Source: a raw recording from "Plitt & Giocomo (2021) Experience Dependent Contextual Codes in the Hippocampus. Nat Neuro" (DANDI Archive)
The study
Head-fixed mice ran virtual linear tracks whose appearance was blended between two extremes (morph 0 and morph 1), during two-photon imaging of hippocampal CA1 through an implanted cannula. Groups had different prior exposure to the blends; the study asks how experience shapes the way CA1 represents position and context.

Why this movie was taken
It is one of many recordings in the collection, not chosen for its content. Awake male mouse R2 (CaMKII-cre hemizygous), rare morph group (trained largely on the extremes). GCaMP6f in excitatory neurons of the CA1 pyramidal layer brightens as calcium rises with firing. Left: fluorescence. Right: same field, rise above each pixel's clip median divided by local noise; active cells are bright spots, fine speckle is noise. Clip 0-44.95 s, 140 frames, each averaging 5 raw frames (about 0.32 s), then aligned and smoothed over neighbouring frames, so fast events are blurred; pixels binned 2x2. Scale not recorded. Lap 2 (morph 0.5) ends 1.0 s; lap 3 (morph 1) 2.8-16.8 s; lap 4 (morph 1) 18.8-31.2 s; lap 5 (morph 0) from 32.9 s. Rewards 10.7, 22.6, 42.8 s. Lick bouts 4.9-13.1, 21.0-25.8, 27.4-27.6, 35.3-45.0 s.

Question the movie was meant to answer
Which CA1 cells are active, and when, relative to track position, track appearance, running and reward?

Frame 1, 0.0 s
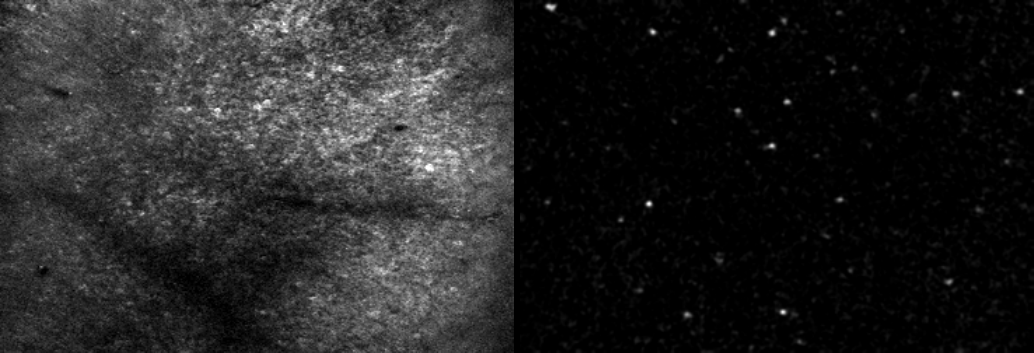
The tissue is the pyramidal layer of hippocampal CA1, a sheet of tightly packed excitatory neurons crossed by dark, branching bands that are probably blood vessels or their shadows. Each pyramidal cell combines input from CA3 and entorhinal cortex under strong local inhibition, so few cells fire at once. In other work, many fire in bursts at one part of a track (place cells), and a change of surroundings can switch which cells fire, called remapping. Spikes open voltage-gated calcium channels, and GCaMP6f reports the calcium rise with a decay of some hundreds of milliseconds, so a bright cell may have fired slightly earlier. The coming laps test whether the active set follows position, track appearance (two morph 1 laps, then morph 0), running or reward.

Now the mouse is finishing lap 2, in the ambiguous morph 0.5 track, without licking. Only a dozen or so scattered, soma-sized spots stand above their own baselines, while most of the layer is quiet. Active cells lie far apart among silent neighbours, as expected of CA1, where nearby cells need not share fields. Some may be coding the track's end, but one frame cannot separate place firing from other activity. Cells bright only in raw fluorescence may simply hold more indicator or resting calcium.

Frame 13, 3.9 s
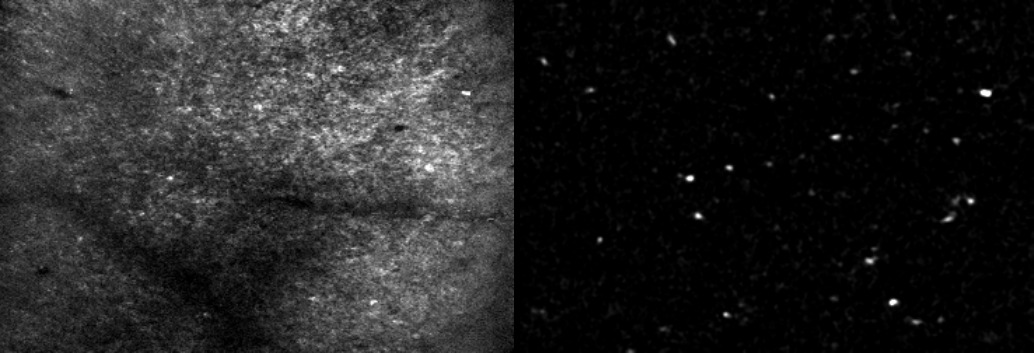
Activity passes from one sparse set of pyramidal cells to another as the mouse leaves lap 2, crosses the gap between laps and starts the morph 1 track. Several strong cells come on together at about 1.0 s, just as lap 2 ends, while one that peaked slightly earlier has faded by 1.3 s. By 1.9 s most of these have dimmed and two others dominate, one still bright at 2.6 s and gone by 3.2 s. Activity is modest just after lap 3 begins, then a new scattered group is bright by 3.6 to 3.9 s.

This turnover is what place cells with successive fields would produce, each bursting briefly and its GCaMP6f signal then decaying. The gap activity could instead follow the visual change. The mouse kept running, at a recorded mean of 56 to 66 cm/s, so ripple firing during a pause is an unlikely source. Licking has not started and no reward has come, so neither explains the current set. Lap 4's start will test whether these cells mark early morph 1 track. The soma that stays bright in raw fluorescence without a matching rise supports the caution about baseline brightness.

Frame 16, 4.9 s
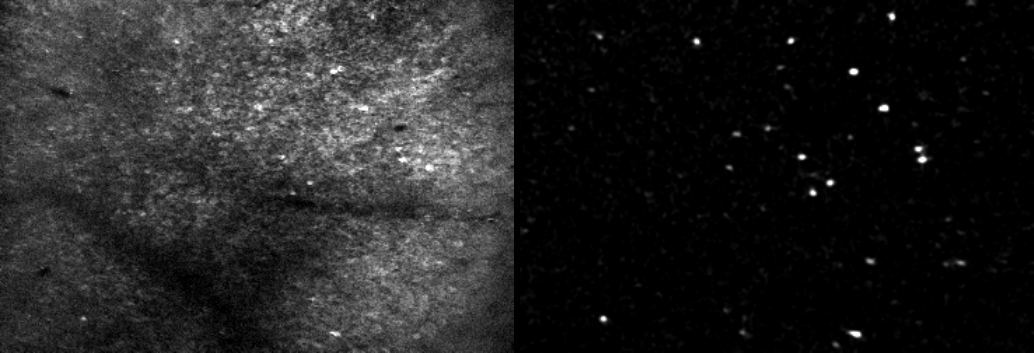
Firing passes to new pyramidal cells in overlapping steps as the mouse moves further into its morph 1 lap. The strongest cell of the 3.9 s set, near the edge of the imaged layer, is still bright at 4.2 s, weak at 4.5 s and almost gone by 4.9 s. Two central cells rise by 4.2 s and peak near 4.5 s, two others become strong at 4.5 s and stay so, and an adjacent pair is faint at 4.5 s but bright at 4.9 s, when several more cells join.

Staggered onsets fit a chain of overlapping place fields better than one population-wide burst, though running speed or elapsed time could also order them. Licking starts only at 4.9 s, so the cells already rising at 4.2 s are not responding to it; the latest could be related to licking or its preparation. The pair may simply have overlapping fields by chance, since their neighbours stay quiet. Lap 4 can test whether this order repeats.

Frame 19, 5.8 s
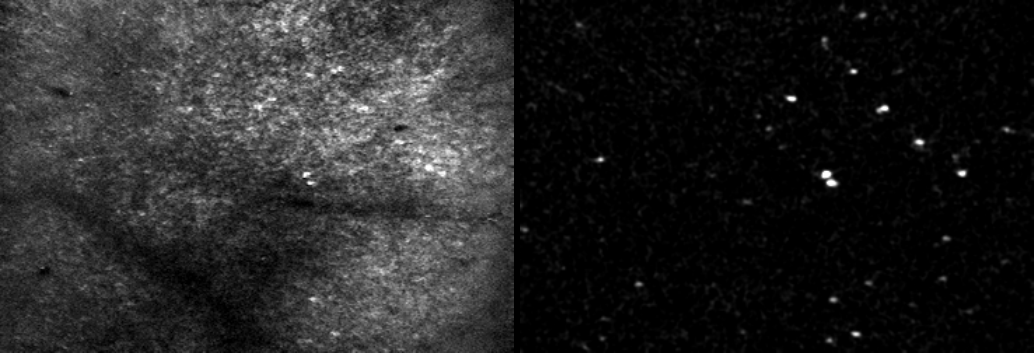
The active set keeps turning over as the mouse runs on through lap 3, and it does so while licking is under way. Licking as such therefore cannot explain the sequence, although single cells could still be tied to it. Two central cells bright at 4.9 s have largely faded by 5.2 s, and the adjacent pair is nearly gone by 5.5 s, as expected when firing stops and GCaMP6f decays.

Another central cell strengthens by 5.2 s, and its immediate neighbour, faint then, is strong from 5.5 s. Two more cells go from faint at 5.5 s to bright at 5.8 s. A third soma beside the faded pair also lights up; all three were faintly separate at 5.5 s, so this is a different cell, not a shifted image.

One of the cells strong since 4.5 s is still bright at 5.8 s, longer than decay alone would allow, so it probably kept firing across a wider field. Reward is still about 5 s away, so its delivery drives none of this.

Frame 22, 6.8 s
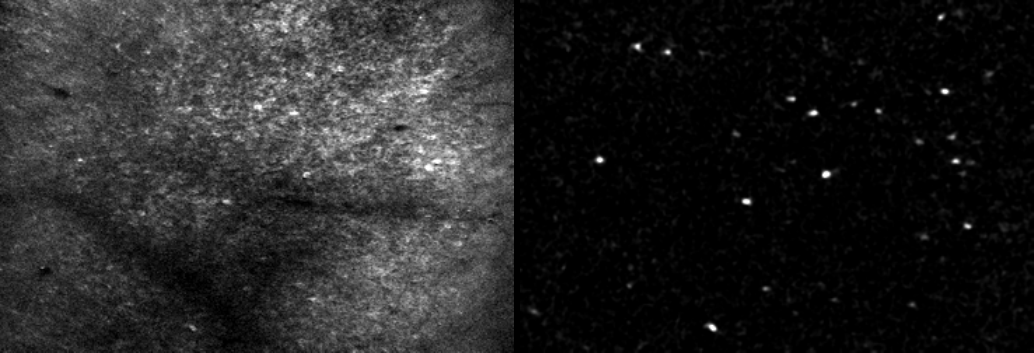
Pyramidal cells keep handing activity on as the mouse runs through lap 3, although the track appearance is constant and licking continues. A constant morph 1 signal or licking as such would not produce this ordering; advancing position remains the better explanation, with elapsed time still possible.

Close neighbours show that timing is set cell by cell. In the touching central pair, one soma dims by 6.1 s and is gone by 6.5 s, about as fast as GCaMP6f should decay once firing stops, while its partner stays bright to 6.8 s and so probably keeps firing. In two other close pairs, one cell fades as its neighbour takes over. Shared neuropil signal would not separate them like this; each cell probably has its own mix of CA3 and entorhinal drive.

Elsewhere, one cell turns on by 6.1 s, another is strong by 6.5 s, and several more join by 6.8 s, including two well away from the central group. Lap 4 must show whether this order repeats.

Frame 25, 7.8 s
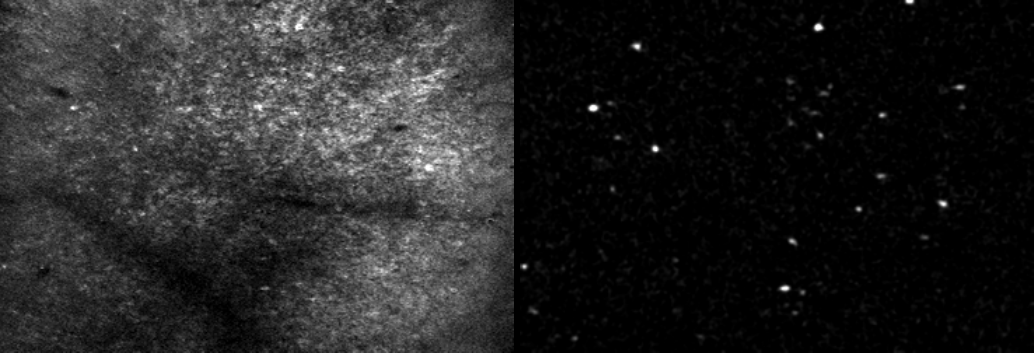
The mouse runs on through lap 3, and within about a second nearly all of the strong pyramidal cells are replaced. Four cells strong at 6.8 s, spread from the central layer to the field's edge, dim together by 7.1 s and are almost gone by 7.4 s, consistent with GCaMP6f decay once bursts end.

Their successors start at staggered times. One cell is faint at 7.1 s and bright from 7.4 s, and another lags it by about one step, becoming bright only at 7.8 s. In a further close pair, one cell fades by 7.4 s as its neighbour takes over. Licking continues and reward is still 3 s away, so position or elapsed time remains the likelier order.

One cell, moderate at 6.8 s, surges at 7.1 s, holds at 7.4 s and weakens by 7.8 s. Its soma looks triangular, with hints of short processes in raw fluorescence. This was probably a stronger burst, with calcium also rising in its proximal dendrites.

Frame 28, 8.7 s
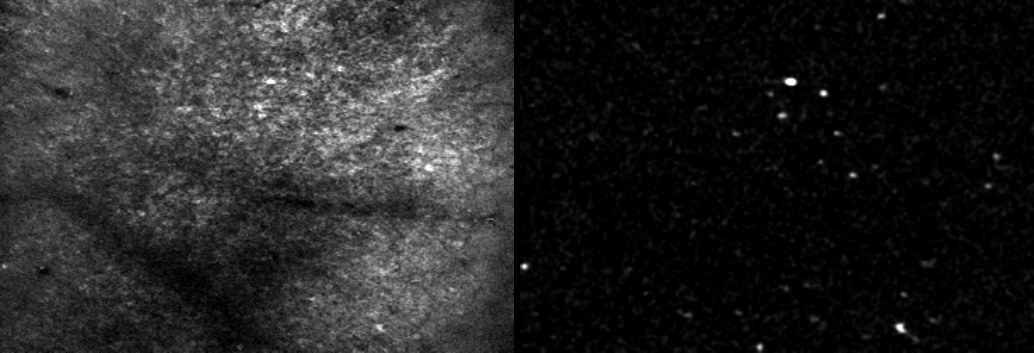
The mouse runs on through lap 3, and the active set turns over again, leaving fewer strongly active pyramidal cells by 8.7 s. Several cells that led at 7.8 s are still bright at 8.1 s, then fall together to faint or absent by 8.4 to 8.7 s, as expected if their bursts ended and GCaMP6f decayed.

Two nearby cells, faint at 7.8 s, are strong from 8.1 s. One stays very bright through 8.7 s while the other weakens, so shared onset does not mean shared field width. One cell at the field's edge is bright throughout, probably through continued firing. In another close pair, one cell rises at 8.4 s as its neighbour fades.

A cell near the opposite edge is weak at 8.4 s and bright by 8.7 s, with a short tail that is probably a proximal dendrite sharing the calcium rise. Reward is still 2 s away, so reward approach is a possible influence alongside position or time, but delivery is not.

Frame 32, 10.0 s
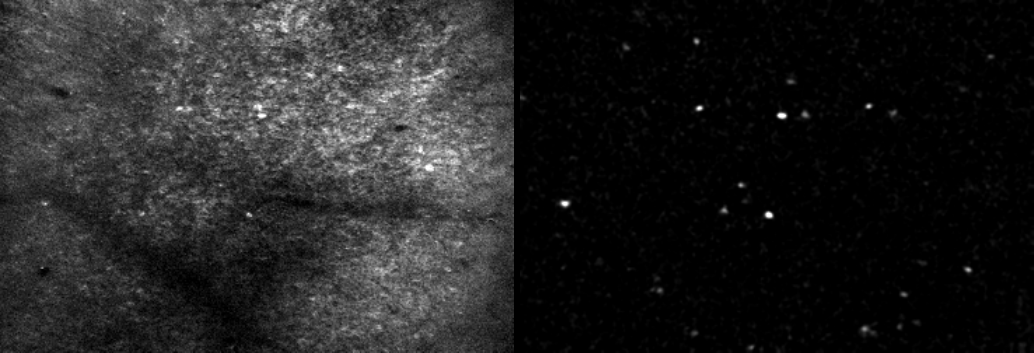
The mouse nears the lap 3 reward at 10.7 s, and the pyramidal cells keep replacing one another in small, staggered steps, with no layer-wide surge. The strongest cell at 8.7 s dims gradually from 9.4 s and is faint by 10.0 s, while its near neighbour drops to faint within one step. The first cell's firing probably tapered off rather than stopping at once. The tailed cell near the field's edge also weakens from 9.4 s and is nearly gone by 10.0 s.

A moderately active central cell surges by 9.1 s and stays bright through 10.0 s, so it probably keeps firing. Others join one by one: a cell near the field's edge by 9.4 s, another near the end of the dark vessel-like band by 9.7 s, and two more by 10.0 s. Two nearby cells rise and fade within this interval, suggesting narrow fields.

All these onsets precede reward delivery, so position, time or reward approach could drive them. Lap 4's reward comes only 3.8 s into the lap, against 7.9 s here, and may help separate these.

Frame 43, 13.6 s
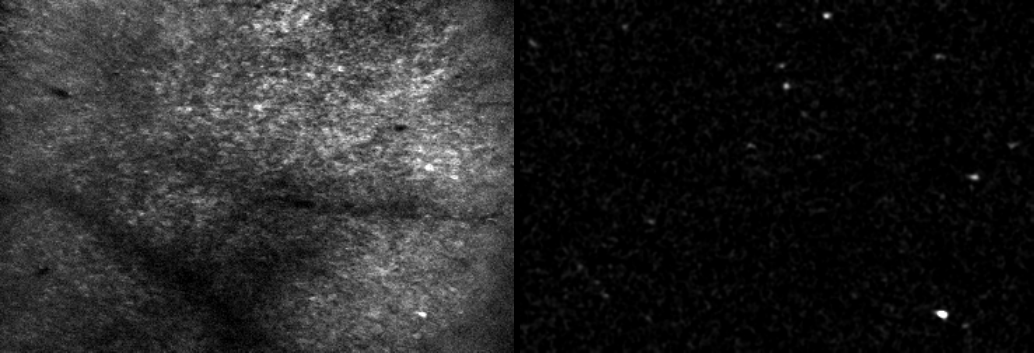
The chain of firing collapses around the reward, because the mouse has almost stopped. It had been covering about 32 cm/s, but its recorded mean speed falls to 5 cm/s over 10 to 12 s and 8 cm/s over 12 to 14 s, with the track position nearly fixed at 360 to 366 cm. By 10.7 s, when reward arrives, most cells bright at 10.0 s are faint and only two strong ones have replaced them. A few more light up by 11.3 s, but by 12.3 to 12.9 s almost the whole layer is near baseline. No layer-wide reward burst appears.

Licking continues to 13.1 s, so it does not sustain firing. Elapsed time alone would predict further turnover, so this lull weakens that explanation. A stalled position explains it better: the mouse enters no new fields, and in other work running also supports place-cell firing.

One cell near the field's edge rises from 10.7 s, is bright at 11.0 to 11.6 s and nearly silent by 12.3 s, then rises again from 12.9 s and is strong at 13.6 s alongside a few others. The mouse hardly moved between its two bouts, so place alone does not set its firing. It may have a field near the stopping point that is gated by movement; reward-related or ripple firing is also possible.

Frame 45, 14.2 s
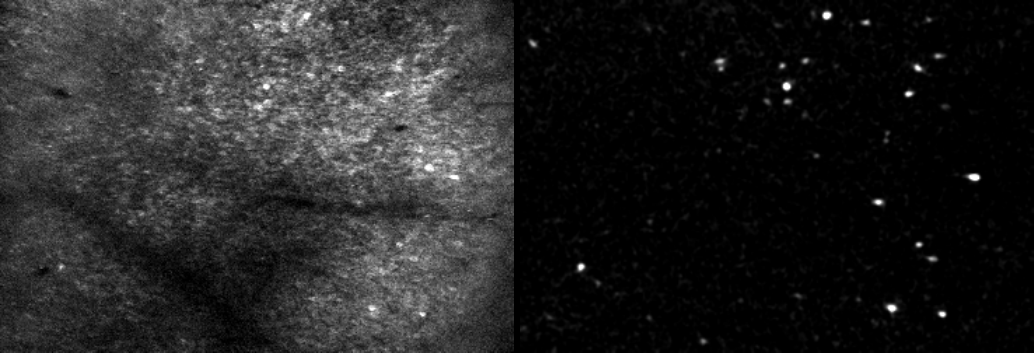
The CA1 layer comes out of its lull, and the firing sequence restarts about a second after licking ends, as the mouse sets off again from 366 cm. A cell near the field's edge, almost alone in being strongly active at 13.6 s, is still bright at 13.9 s but clearly weaker by 14.2 s. Three cells weak to moderate at 13.6 s are strong by 13.9 s and stay so, probably through continued firing. Others are faint at 13.9 s and bright at 14.2 s, and about ten more appear only then.

This staggered build-up, with the first cell already declining, fits the mouse running on from the reward site into successive place fields: recorded speed rises from a mean of 8 cm/s over 12 to 14 s to 31 cm/s over 14 to 16 s. A single ripple lasts about a tenth of a second, so it would not easily explain the growth, although several ripples blurred by frame averaging could. With neither licking nor reward delivery under way, movement toward the track's end is the likelier drive. The newly active cells remain scattered among silent neighbours, so the restart is selective rather than a general rise in excitability.

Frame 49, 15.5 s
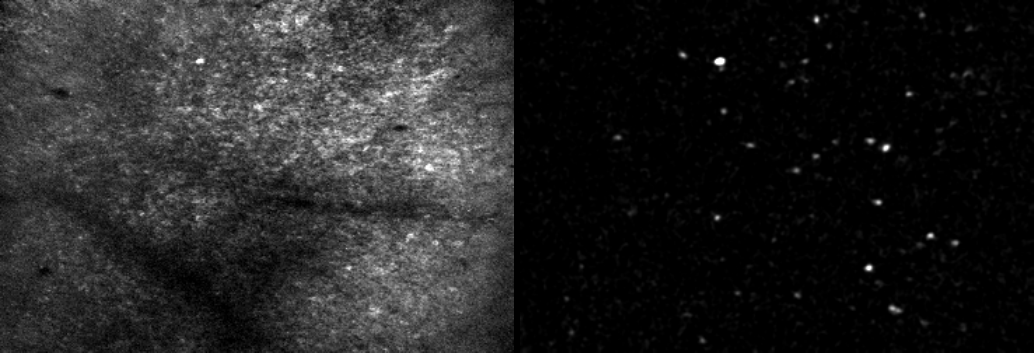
The restarted sequence moves on as the mouse covers the last part of lap 3, with successive cells taking over rather than the restart set firing on together. Two of the strongest cells at 14.2 s, one central and one beyond the large vessel-like band, are faint or gone by 14.9 to 15.2 s, while a third near the field's edge fades more gradually and is absent by 15.5 s.

One upper cell climbs from moderate to very bright by 14.9 s and stays there, so it probably keeps firing across a wider field. A cell just below it fires more briefly, bright at 14.9 s and faint by 15.5 s. Two others are weak at 15.2 s and bright by 15.5 s, and in a close pair one cell rises as its neighbour fades.

Over a second of staggered replacement makes ripples a weaker explanation for the restart, and so does the mouse's recorded running, which averages 31 cm/s and carries it from 366 cm at 14 s to 427 cm at 16 s. With no licking or reward delivery, position near the track's end is the likelier driver, though elapsed running time remains possible.

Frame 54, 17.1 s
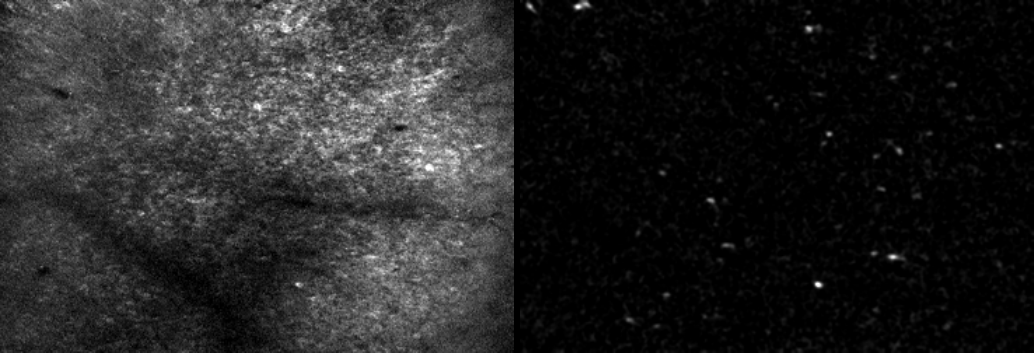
The sequence runs out to the end of lap 3, and as the track ends at 16.8 s the CA1 layer thins to a few strongly active pyramidal cells among weaker ones. The upper cell, very bright since 14.9 s, weakens by 16.2 s and is gone by 16.5 s, as expected once its firing stops. An elongated soma and a cell near the upper edge are strong by 16.2 s, and another joins at 16.5 s. In two close pairs, one cell fades as its neighbour rises, again pointing to cell-by-cell timing.

By 17.1 s most of these are faint. One cell and another soma with a short tail, both faint at 16.8 s, are now bright, so the gap between laps still recruits cells. They may be coding the track's end, or responding to the change in visual scene. Bright spots at the very edge could reflect alignment error. This thinning is much milder than the reward lull: about ten cells are detectably active here, against about one then. The mouse is still running, at a recorded mean of 45 cm/s, which fits a layer that is driven but has lost the track scene, rather than one quieted by stopping.

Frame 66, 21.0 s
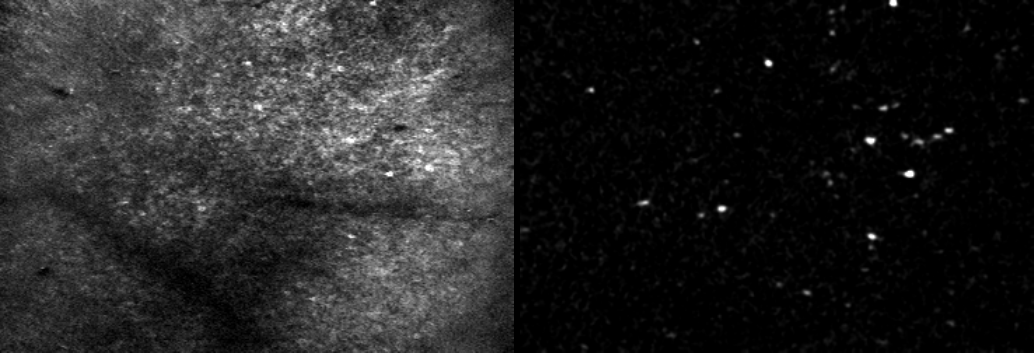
The CA1 layer stays sparse through the gap between laps and into the start of lap 4, the second morph 1 lap, then begins to repeat the sequence of lap 3. The tailed cell is still moderately active at 17.8 s but gone by 18.4 s, while its partner from 17.1 s drops to faint sooner. Another cell fires only around 18.1 to 18.8 s, so CA1 is not simply shut off in the gap.

Soon after lap 4 begins, one cell dominates from 19.1 to 20.1 s and is weak by 20.4 s. It is the same cell that led the start of lap 3 at 3.2 to 3.6 s, in each case within about the first metre of track, which supports a field near the start. A second, weaker cell rises beside it in time by 19.7 s. Two of the strongest cells at 21.0 s are already weakly active at 20.4 s, so lick onset at 21.0 s did not start them, although licking preparation could contribute.

Other cells from the first part of lap 3 return, one at 4.2 and 20.7 s, another at 3.9 and 20.1 s. Only some come back, so each lap also recruits cells of its own. At this stage both laps are run fast, so distance and elapsed time still predict nearly the same order.

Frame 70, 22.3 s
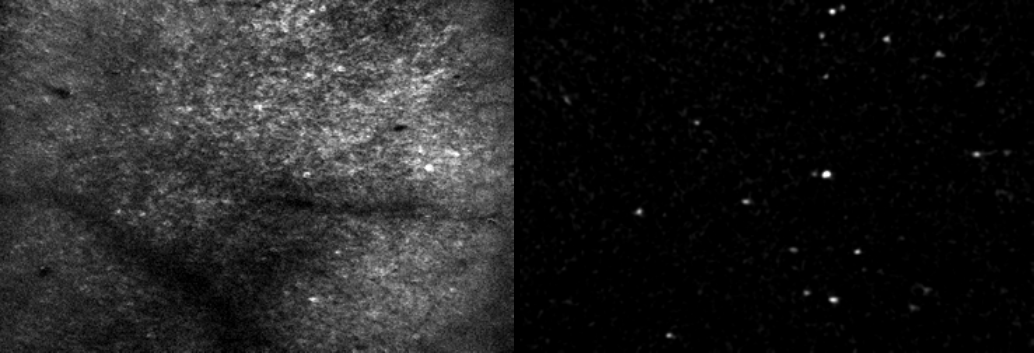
The mouse runs on through lap 4 toward its reward at 22.6 s, and the pyramidal cells again hand activity on in steps, although licking is continuous. Two of the strongest cells at 21.0 s weaken by 21.3 s and are faint or gone by 21.7 s. Two nearby cells surge together at 21.3 s, hold to 21.7 s, then drop to faint by 22.0 s, as expected of brief bursts followed by GCaMP6f decay; one of them had its peak at 5.8 to 6.5 s in lap 3, near 200 cm in both laps. A cell with a short process, probably a proximal dendrite, takes over from 21.7 to 22.0 s. Another cell near the dark vessel-like band is moderate at 22.0 s and very bright by 22.3 s. It is the soma of lap 3's touching pair that outlasted its partner, and now its partner stays almost silent.

Across the first 240 cm, fourteen cells are active in both morph 1 laps, and they peak in nearly the same order, as a repeated place-cell sequence should. Most cells active in one lap are missing in the other, so single-lap firing is unreliable.

By 22.3 s fewer cells are strongly active, so the layer thins before reward delivery. The mouse is then arriving at 244 cm, where it halts, so braking may already be withdrawing the drive.

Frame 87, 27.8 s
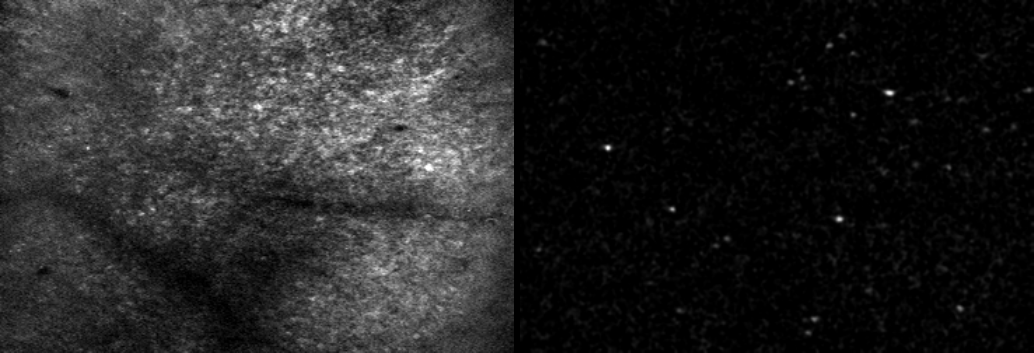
The CA1 layer falls into a second lull around reward (22.6 s), with one pyramidal cell as a striking exception. The mouse has stopped at 244 cm, at a recorded mean of 3 cm/s from 22 to 26 s. The cell near the vessel-like band, dominant at 22.3 s, is silent by 23.3 s, and only a few others replace it. This drop also occurred in lap 3 but comes about 4 s earlier in the lap here, so it follows reward or stopping rather than elapsed time. Licking continues to 25.8 s and again fails to sustain the wider sequence.

The exceptional cell is absent at 22.3 s, rises at 22.6 s, is intense from 23.0 to 26.5 s and is near baseline by 27.8 s. That far outlasts GCaMP6f decay, so it probably fires repeatedly. It stayed silent when the mouse ran past this place in lap 3, and also at the lap 3 reward. A fixed place field, reward or licking alone therefore does not explain it; it may join place with stopping. In other head-fixed mice, a subset of CA1 place cells keeps encoding location during immobility [PMC13400744].

A second cell peaks at 23.0 s. Another fires from 23.6 to 24.3 s, and it is the cell that dominated the start of this lap. It was also weakly active at 22.3 s, so it may have a second field; reactivation of the lap's start during the pause, as in replay, is a further guess.

As running resumes (32 cm/s over 26 to 28 s), different scattered cells appear at 26.5 to 27.8 s, a weaker restart than in lap 3.

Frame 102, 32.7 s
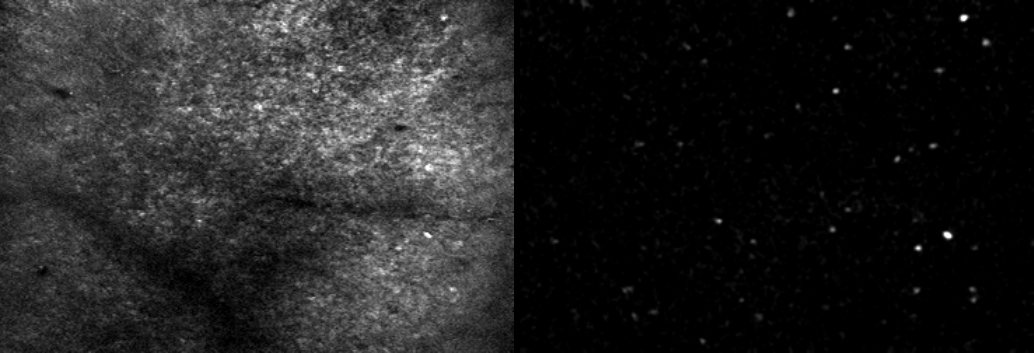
The restarted sequence carries the mouse through the rest of lap 4 without licking, reward or a large synchronous burst, while it runs at a recorded mean of 55 to 66 cm/s. Two pyramidal cells active at 27.8 s are still bright at 28.5 s, joined by several others, and nearly all have faded by 29.4 s. One of those that joins at 28.1 to 28.5 s was the brightest cell at 8.7 s in lap 3. It fires near 280 to 300 cm in both laps, although the pause makes this about 9.5 s into lap 4 against 5 to 7 s into lap 3, so its firing follows position rather than a clock. Of the cells that follow, two last to 30.4 s. One cell below the large vessel-like band strengthens from 30.4 to 31.0 s and is gone by 31.7 s.

As in lap 3, few strong cells remain near the track's end. One intense cell spans the lap end (31.2 s), bright at 31.0 and 31.7 s but gone by 32.7 s. The same cell was bright at 1.0 to 1.6 s as lap 2 ended, though not at the end of lap 3, so it probably codes the track's end unreliably.

In the gap, another cell is moderate at 31.7 s and very strong from 32.0 s, joined by a new cell near the layer's edge. It also fired in both earlier gaps, weakly near 2.3 s and more strongly at 18.4 s, so it seems to mark the interval between laps. Its onset is not remapping to morph 0, which has not yet appeared.

